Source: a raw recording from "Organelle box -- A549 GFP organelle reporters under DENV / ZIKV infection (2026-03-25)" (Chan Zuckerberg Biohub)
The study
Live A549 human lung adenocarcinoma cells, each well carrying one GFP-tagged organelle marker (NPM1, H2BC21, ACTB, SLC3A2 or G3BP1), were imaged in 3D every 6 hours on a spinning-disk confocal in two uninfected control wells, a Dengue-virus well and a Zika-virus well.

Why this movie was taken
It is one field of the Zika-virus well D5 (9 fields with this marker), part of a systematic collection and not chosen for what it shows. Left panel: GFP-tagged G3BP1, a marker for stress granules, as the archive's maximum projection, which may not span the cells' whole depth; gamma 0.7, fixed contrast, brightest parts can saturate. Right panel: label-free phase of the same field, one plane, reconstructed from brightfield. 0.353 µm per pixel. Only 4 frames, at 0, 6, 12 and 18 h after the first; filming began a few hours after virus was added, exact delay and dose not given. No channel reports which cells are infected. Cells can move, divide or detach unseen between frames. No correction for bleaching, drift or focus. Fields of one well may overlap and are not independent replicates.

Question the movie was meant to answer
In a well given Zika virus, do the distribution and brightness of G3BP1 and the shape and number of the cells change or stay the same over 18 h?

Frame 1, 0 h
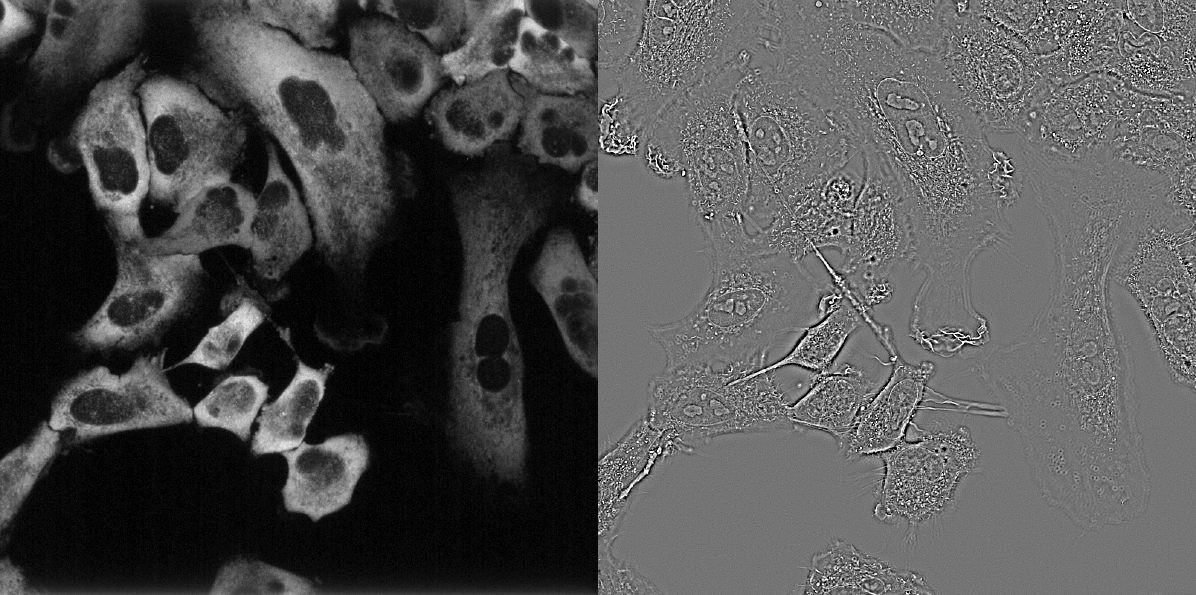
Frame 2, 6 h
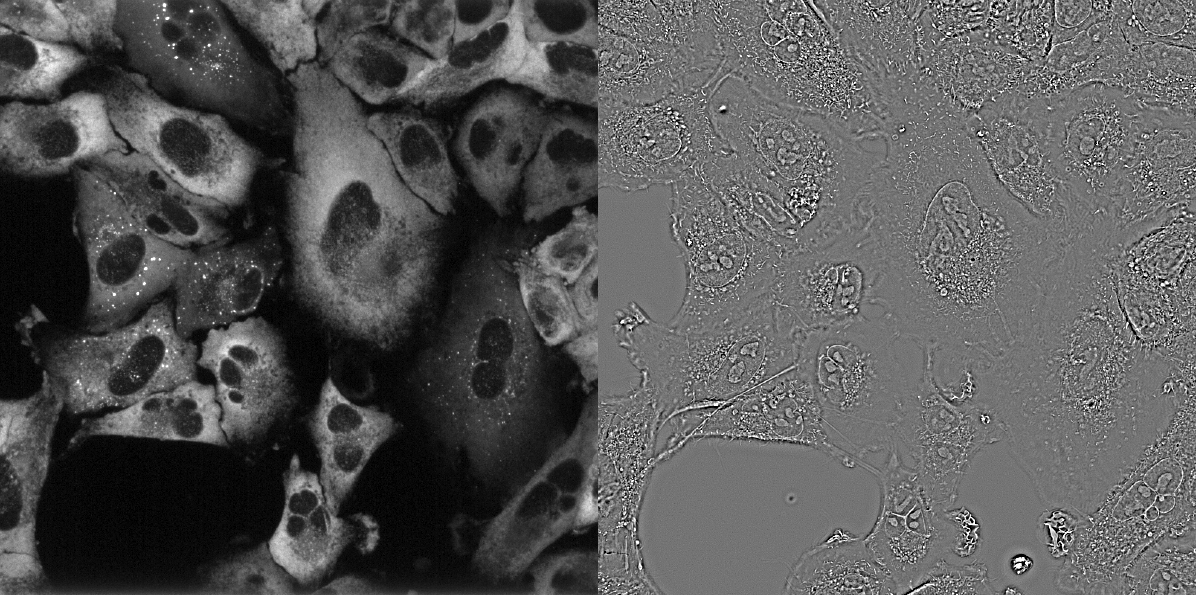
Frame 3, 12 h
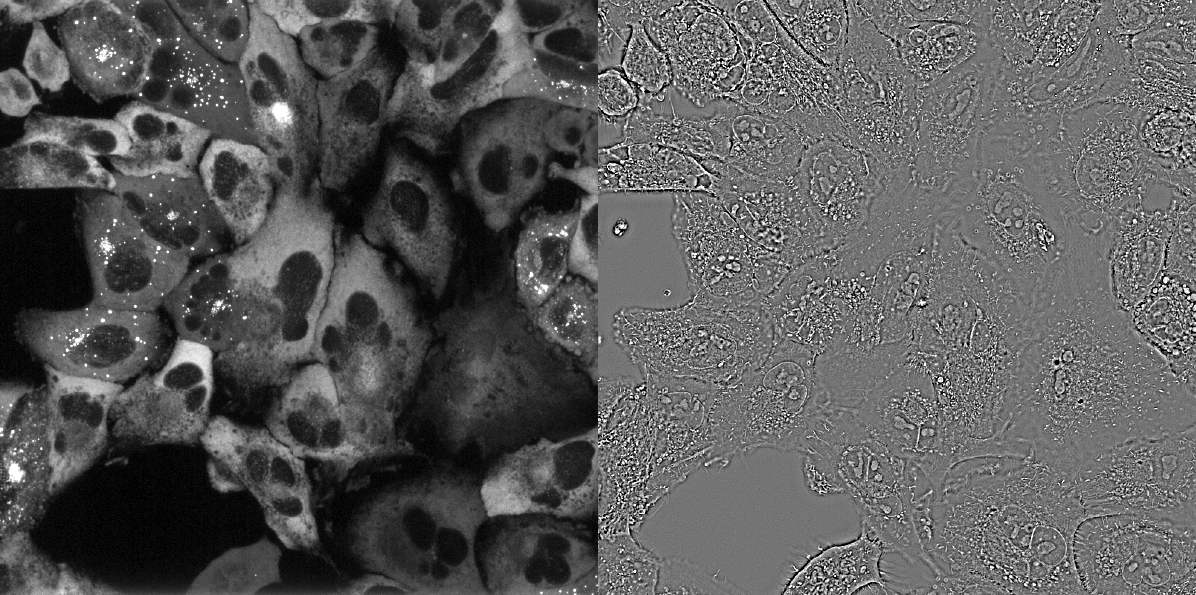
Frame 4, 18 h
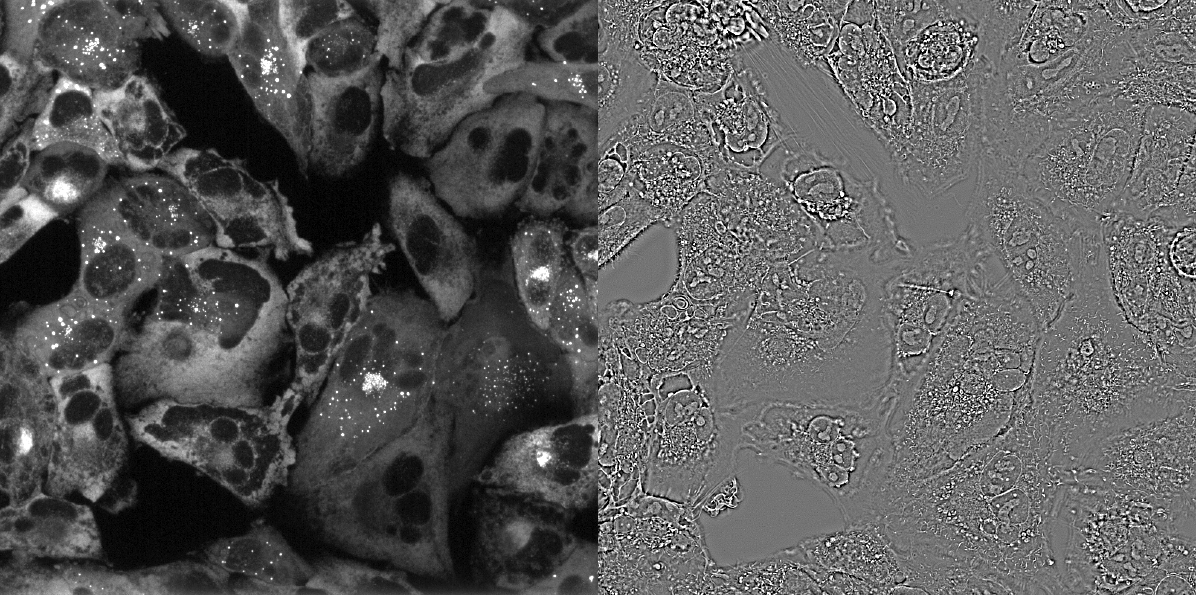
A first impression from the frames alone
Two condensate populations within one cell: a packed juxtanuclear cluster and isolated round outer granules. Single cells hold a tight group of granules near the nucleus and separate round granules scattered through the cytoplasm. Tightly packed granules in the left-gap cells are still resolved as separate at 18 h, which is unexpected if they were freely fusing liquid droplets. The two groups could be one kind of granule at different stages of transport. They could also differ in composition: stress granules versus RNase L bodies, or G3BP1 near viral ER. Coexistence within a cell would mean PKR and RNase L outputs need not be alternatives.

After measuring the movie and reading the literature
Some virus-exposed cells cluster G3BP1 granules beside nucleus
In wells given Zika or Dengue virus, about half of the granule-bearing cells (28 of 60 by eye at 18 h) have a knot of G3BP1 granules near the nucleus plus scattered granules; whether these are two different kinds of granule could not be tested here.

What cannot be tested comes first. The movie has no marker for granule composition, centrosome, microtubules or virus, and six-hour steps rule out tracking. So the claim of two condensate kinds in one cell is untested; the only proxy, granule size, gives it little support.

When a cell halts protein synthesis, G3BP1 can condense from the cytoplasm into granules. The layout the first reader described is real: the left-gap cells at 12 and 18 h and the lower-centre cell at 18 h hold a juxtanuclear knot and scattered granules. It is not general. By eye at 18 h, 28 of 60 granule-bearing cells in four virus-well fields show it; 21 have scatter without a clear knot and 11 a saturated blob. Against random placement, clustering is clear in 3 of 9 late cell-frames (cells A and E), marginal in three and not significant in three; other detector settings gave weaker values. Cells A and B at 6 h had no significant knot.

It is not Zika-specific: three Dengue cells show it, one with the knot between four nuclei. Neither uninfected field does, though many uninfected cells have one small G3BP1 spot, often beside the nucleus. There is one Zika well and one Dengue field, and infection is unmarked.

Size does not separate inner from outer granules in 7 of 9 cell-frames. In two, A18 and E18, inner granules are larger, but most inner peaks there are clipped; B18 leans the other way, and some large peripheral granules may escape a median. Brightness cannot be compared.

Could the projection make the knot? Granule-free cytoplasm near the knot is 0.72-1.04 times as bright as elsewhere, while granules are 2.7-7.8 times denser, so thickness alone does not explain the nine measured cell-frames. Stacking may still contribute, and may explain the saturated blobs. Nor do neighbours in a projection need to touch, so 'unfused' says nothing firm about liquidity; RNase L bodies themselves fuse.

My best guess is one granule class partly gathered at a juxtanuclear hub. The hub's identity and any transport are inference. Attraction to viral ER is the main rival: G3BP1 meets Zika envelope in Huh7 but was not enriched in replication organelles in A549. Mixed stress granules and RNase L bodies remain possible, though A549 work calls them generally mutually exclusive.

The record has no paper. The nearest opened paper shows scattered G3BP granules coalescing near the nucleus, dependent on microtubules, under arsenicals in HeLa. What is left as new is only the virus-exposed setting and persistence of scattered granules beside the knot.

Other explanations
1. Two compositional classes (stress granules plus RNase L bodies) in a cell: about 10%. For: two spatial patterns; size differs in 2 of 9 cell-frames; some large peripheral granules. Against: 7 of 9 show no significant size difference, a weak test that cannot read composition; A549 papers call the two generally mutually exclusive. Not excluded.
2. Knot = G3BP1 granules drawn to a viral ER/replication compartment: about 20%. For: G3BP1 is with Zika replication complexes and envelope protein in Huh7; a hazy bright perinuclear area at 12 h lies where E18's knot appears. Against: in A549, G3BP1 did not enrich in flavivirus replication organelles. No viral marker here.
3. Projection/thickness: about 10% as the whole cause. Tested with diffuse signal as a thickness proxy: granule-free cytoplasm within 5.5 µm of the knot is 0.72-1.04 times that beyond 7 µm in 9 of 9 cell-frames, while granule density is 2.7-7.8 times higher. So thickness alone does not explain these cells. It can still stack granules and may explain the 11 saturated blobs.
4. About 5%: something else, including a general late-stress or dying-cell effect not specific to infection.
The 'unfused, so not liquid' argument is untestable: projected neighbours need not touch, granules cannot be followed across 6 h, and RNase L bodies themselves fuse.

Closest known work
Nearest: PMC3216988 (opened): HeLa under arsenicals; small G3BP granules form throughout the cytoplasm, then coalesce near the nucleus, dependent on microtubules. Same: dispersed then juxtanuclear. Differs: drug stress, fusion into larger granules, no virus. Left as new: only the setting (virus-exposed A549) and granules remaining scattered alongside the knot.
PMC10830107 (opened): A549; 10% of Zika-infected cells contain SGs at 24 h; SGs enrich PABPC1; G3BP1 not enriched in replication organelles; SGs and RNase L bodies generally mutually exclusive. Differs: fixed cells; passages read do not score knot versus scatter.
PMC7008361 (opened): RNase L bodies small, spherical, liquid-like, fuse. Differs: dsRNA-driven; no knot in passages read.
PMC6613768 (opened): Zika in Huh7; G3BP1 with replication complexes and envelope protein. Sub-populations not in passages read.
PMC13426940 (opened): adenovirus mutants in A549 give SGs or RNase L-like bodies depending on mutant; within-cell mixing not in passages read.
PMC11234502 (opened): review; RNase L bodies in several flavivirus infections; dsRNA foci in Dengue, West Nile, Zika.
PMC8976915 (opened): smaller, more numerous G3BP1 'paracrine granules' in cells given fluid from infected cultures.
PMC7307175 (opened): nothing relevant in passages returned.

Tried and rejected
Three earlier spot detectors were rejected for picking up membrane edges, texture and nuclear specks; with them clustering was weaker or absent (above the 95% random level in A12, E18, F18 only; a check: p<0.05 in A12, B12, C12 only, with B12's automatic 'cluster' lying over the nucleus). A check returned nothing. The a check detector still finds 427-818 peaks per uninfected frame, and its dense-group count is not zero in controls (1-6 groups per frame, against 4-24 in virus-well frames including 0 h), so that movie-wide count does not separate cleanly and was not used.
The movie-wide patch counter, patches with at least 8 small satellites: main 0, 5, 19, 21; ZIKV_3 0, 4, 15, 17; ZIKV_5 1, 4, 10, 15; DENV_0 4, 4, 6, 10; both controls 0 in all frames. It flags bright cytoplasm and counts 4 in DENV at 0 h and 1 in ZIKV_5 at 0 h, so it overcounts.
Knot granules uniformly smaller than outer ones: not supported. My earlier statement that diffuse signal is not raised at the knot had not been measured; it now has. Tracking was impossible.

